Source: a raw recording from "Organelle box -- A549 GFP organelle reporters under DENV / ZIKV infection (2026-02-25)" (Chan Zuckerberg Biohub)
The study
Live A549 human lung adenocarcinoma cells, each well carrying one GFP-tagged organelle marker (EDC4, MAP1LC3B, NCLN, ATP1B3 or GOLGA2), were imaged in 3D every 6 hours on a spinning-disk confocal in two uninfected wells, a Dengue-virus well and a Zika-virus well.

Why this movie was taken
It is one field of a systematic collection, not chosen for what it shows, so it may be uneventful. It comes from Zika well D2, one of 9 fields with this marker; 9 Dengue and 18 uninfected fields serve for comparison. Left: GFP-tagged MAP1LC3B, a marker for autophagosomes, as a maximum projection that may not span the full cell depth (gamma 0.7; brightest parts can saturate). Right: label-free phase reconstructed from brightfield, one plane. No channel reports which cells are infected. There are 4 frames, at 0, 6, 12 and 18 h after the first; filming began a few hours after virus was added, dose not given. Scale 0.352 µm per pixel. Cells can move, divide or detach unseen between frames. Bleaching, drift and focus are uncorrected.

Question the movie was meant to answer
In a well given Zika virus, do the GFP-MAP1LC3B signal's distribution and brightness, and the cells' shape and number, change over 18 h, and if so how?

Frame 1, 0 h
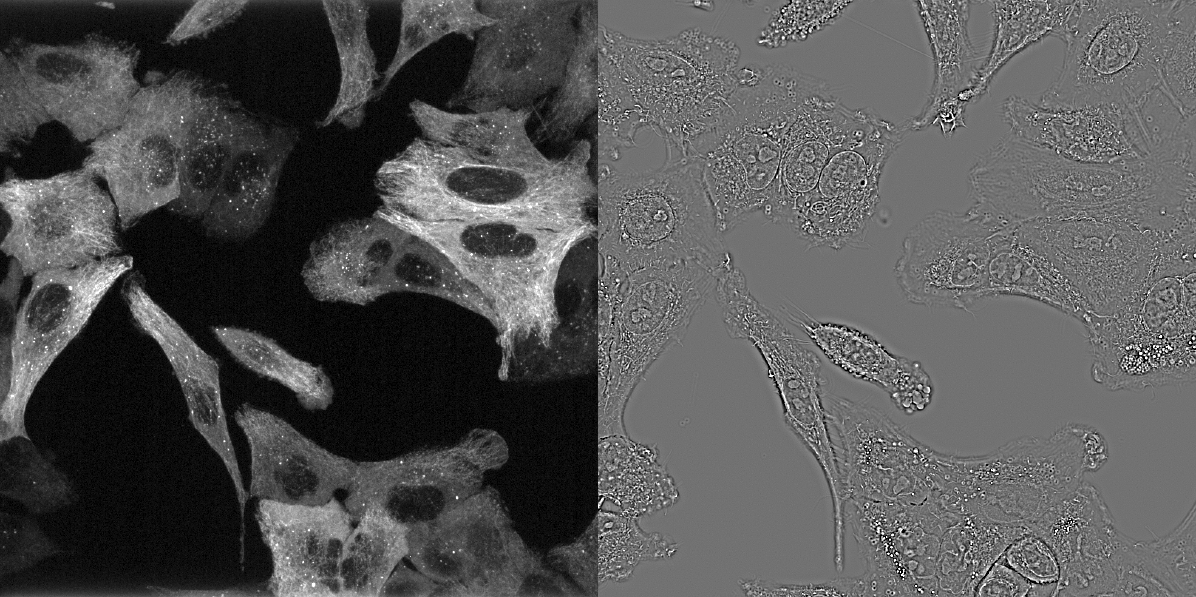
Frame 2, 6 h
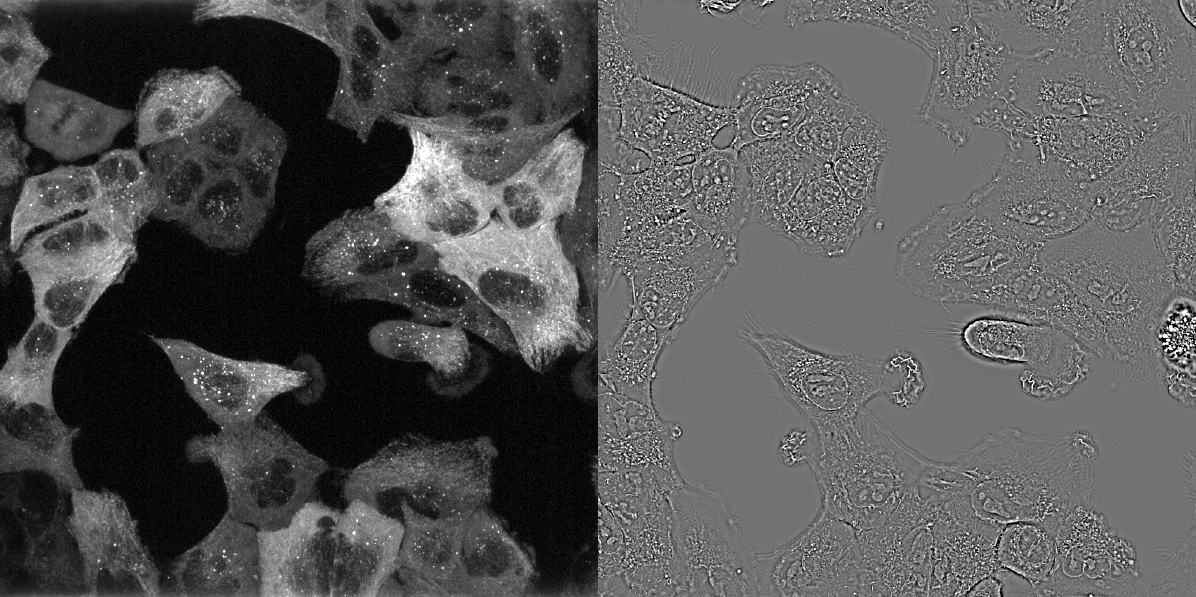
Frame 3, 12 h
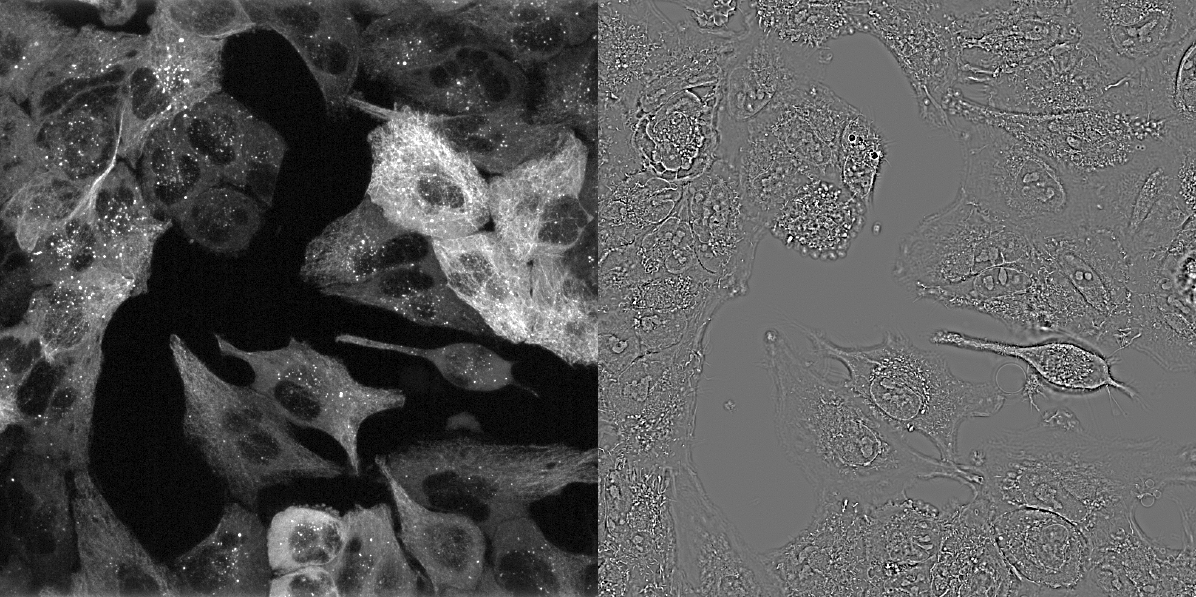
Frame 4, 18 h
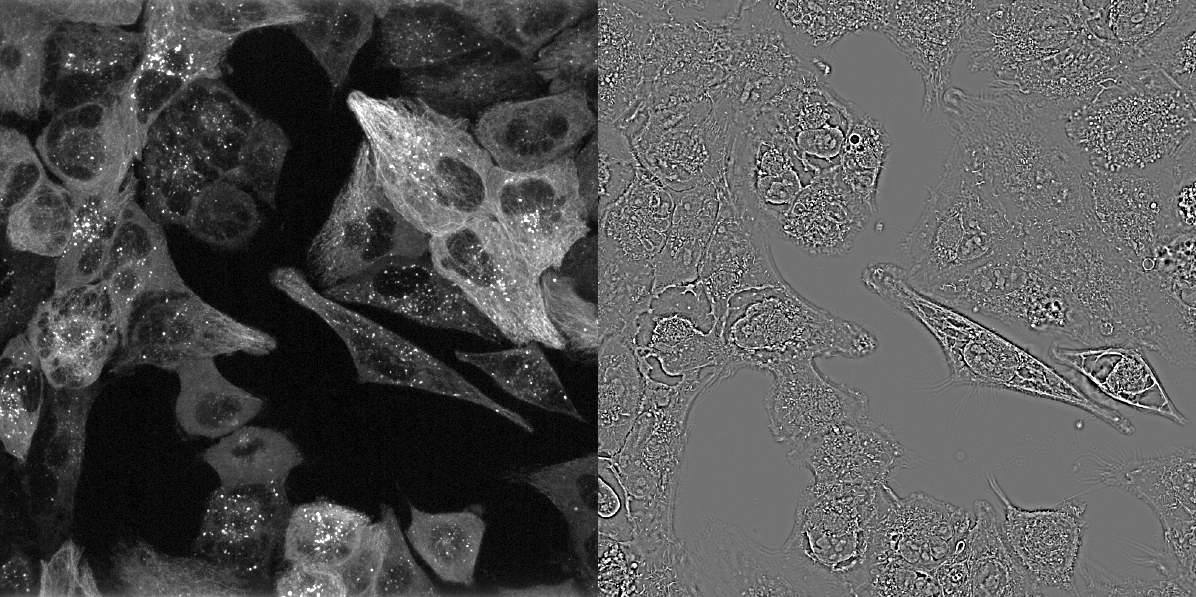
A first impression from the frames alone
Vacuoles form crescents around the nucleus, fencing LC3B puncta inside, while the cell stays polarised. Frames: the clear phase spaces are not randomly scattered. At 18 h they curve around the nucleus or granular centre, and LC3B shows matching dark arcs in the lower left-hand cell. Puncta lie on the nuclear side, and LC3B filaments still run to the extended tip. Established: Zika-linked vacuoles from swollen ER are described in other cells, and viral replication membranes gather around the nucleus. Inference: a swollen perinuclear ER or nuclear envelope could divide the cytoplasm into an inner puncta-rich zone and an outer zone that still supports polarity. A large inward-folded plasma membrane space or an engulfed cell could look the same.

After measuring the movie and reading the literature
Crescent vacuoles around nuclei in virus-well cells
In three of four movies opened from Zika and Dengue wells, and neither of two from uninfected wells, a few lung cells show clear pockets curved around the nucleus by 12–18 hours, but the pockets do not fence in the autophagy spots, and whether virus causes them is untested.

The tests that would settle this could not be run: the z-stack, an ER or plasma-membrane marker, an infection marker, and blinded counts over more wells. The claim of a fence came out against the reader.

Seen: by 12–18 h a few cells contain smooth, sharply rimmed spaces bent round a nucleus and granular mass. In the pointed 18 h cell the crescent has a registered GFP shadow: 5.9, against 20.8 towards the tip and 1.0 in background. Its overlap with the darker inner zone (9.2) is wide. The adjacent cell shows many GFP holes with strands, not one arc, so the match is clear in 1 of 2 cells measured.

Puncta are not confined. They number 0 in the pointed cell's crescent, 7.0 per 100 µm² inside and 13.3 on the tip side; in the adjacent cell they project over the crescent at 16.0 against 18.7 inside. The inner mass of the pointed cell opens towards its tip. That this one cell is both vacuolated and polarised is seen; two functional zones are not.

The form is clear by eye in 3 of 4 virus-well movies, including this one, and in 0 of 2 uninfected movies. ZIKV_0 is equivocal. These numbers cannot establish a virus effect: fields are not independent, each virus has one well, only 2 of 18 uninfected fields were opened, and sites were picked unblinded. Automatic detectors failed, and one gave more hits in the uninfected fields at 18 h.

Could the imaging produce it? A maximum projection can hide a closed space under cytoplasm, stack puncta over it, or darken where a cell is thin. The phase is one plane, so crescents at other depths may be missed, and the two panels need not show the same depth. A pure phase artefact is unlikely where GFP agrees, in one cell.

The best explanation is intracellular vacuolation of a kind already reported for Zika, perhaps swollen ER. Rings of vacuoles round one centre and septa favour it. Against it, a smooth rimmed gap between cells occurs in this same group at 6 h, though that gap reads at background GFP. Gaps, engulfed cells, endosomal vacuoles and well stress remain possible.

The nearest paper opened, review PMC6971992, describes ER-derived vacuoles and paraptosis-like death with Zika. What may be new is only the crescent arrangement and LC3 exclusion in A549, and a like form in a Dengue well; I did not find the primary paper to check. The record has no paper.

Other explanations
1. Gap between overlapping cells or infolded plasma membrane: about 15% for the pointed cell, whose outer rim adjoins a neighbour, and such gaps occur in this group at 6 h; against, honeycomb and multi-lobed forms in single cells. 
2. Cell-in-cell (entosis): about 7%; against, no separate outer-cell nucleus seen in the clearest examples. 
3. Swollen nuclear envelope: about 10%; against, the inner rim usually encloses granules as well as the nucleus. 
4. Macropinosome, endosome or lysosome vacuoles: about 20%; cannot be separated without markers; no LC3 ring seen on the rim in the zooms. 
5. Well, stress or light effect unrelated to virus: about 30%; well and virus are confounded, and only 2 of 18 uninfected fields were opened. 
6. Phase-reconstruction artefact: under 5%; against, the GFP shadow, shown in one cell only. 
Origin and cause overlap, so these need not sum to 100%.

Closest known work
PMC6971992 (nearest; passages opened): review; time-lapse and EM showed extensive ER-derived vacuoles and paraptosis-like death in Zika-infected cells. Same: large vacuoles with Zika. Left as new at most: crescent arrangement and LC3 exclusion in A549, and a like form in a Dengue well. 
PMC7697661 (passages opened): vacuoles in Zika-infected neural progenitors; recounts Monel et al., ER-origin vacuoles in fibroblasts, astrocytes and HeLa. I did not find that primary paper, so its figures may already show crescents. 
PMC13288479 (passages opened): in A549, Zika replication vesicles cluster beside the nucleus in a vimentin cage; same cell line; no vacuole passage returned. 
PMC10754076 (abstract passage opened): flavivirus gathers ER by the nucleus; not clear vacuoles. 
PMC12713146 (passages opened): live LC3 profiling in Zika-infected Huh7; no vacuole passage returned. 
PMC7508361, PMC9555206 (listing only; not opened): Zika with caspase-independent death in myoblasts, and vacuoles in neural progenitors.

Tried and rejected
Three automatic detectors failed on known crescents; their counts are not used, though one setting ran against the reading (13 and 10 hits in uninfected fields at 18 h v 0–6 in virus fields). A first zoom through time was centred on the wrong place, and strips of the left group did not give certain identity. A C-shaped object between uninfected panels at 0 h was part of a rounded cell. Fencing was tested by punctum counts and rejected. The 0 h absence was read from reduced images only. Not run: z-stack, NCLN or ATP1B3 wells, blinded counts.

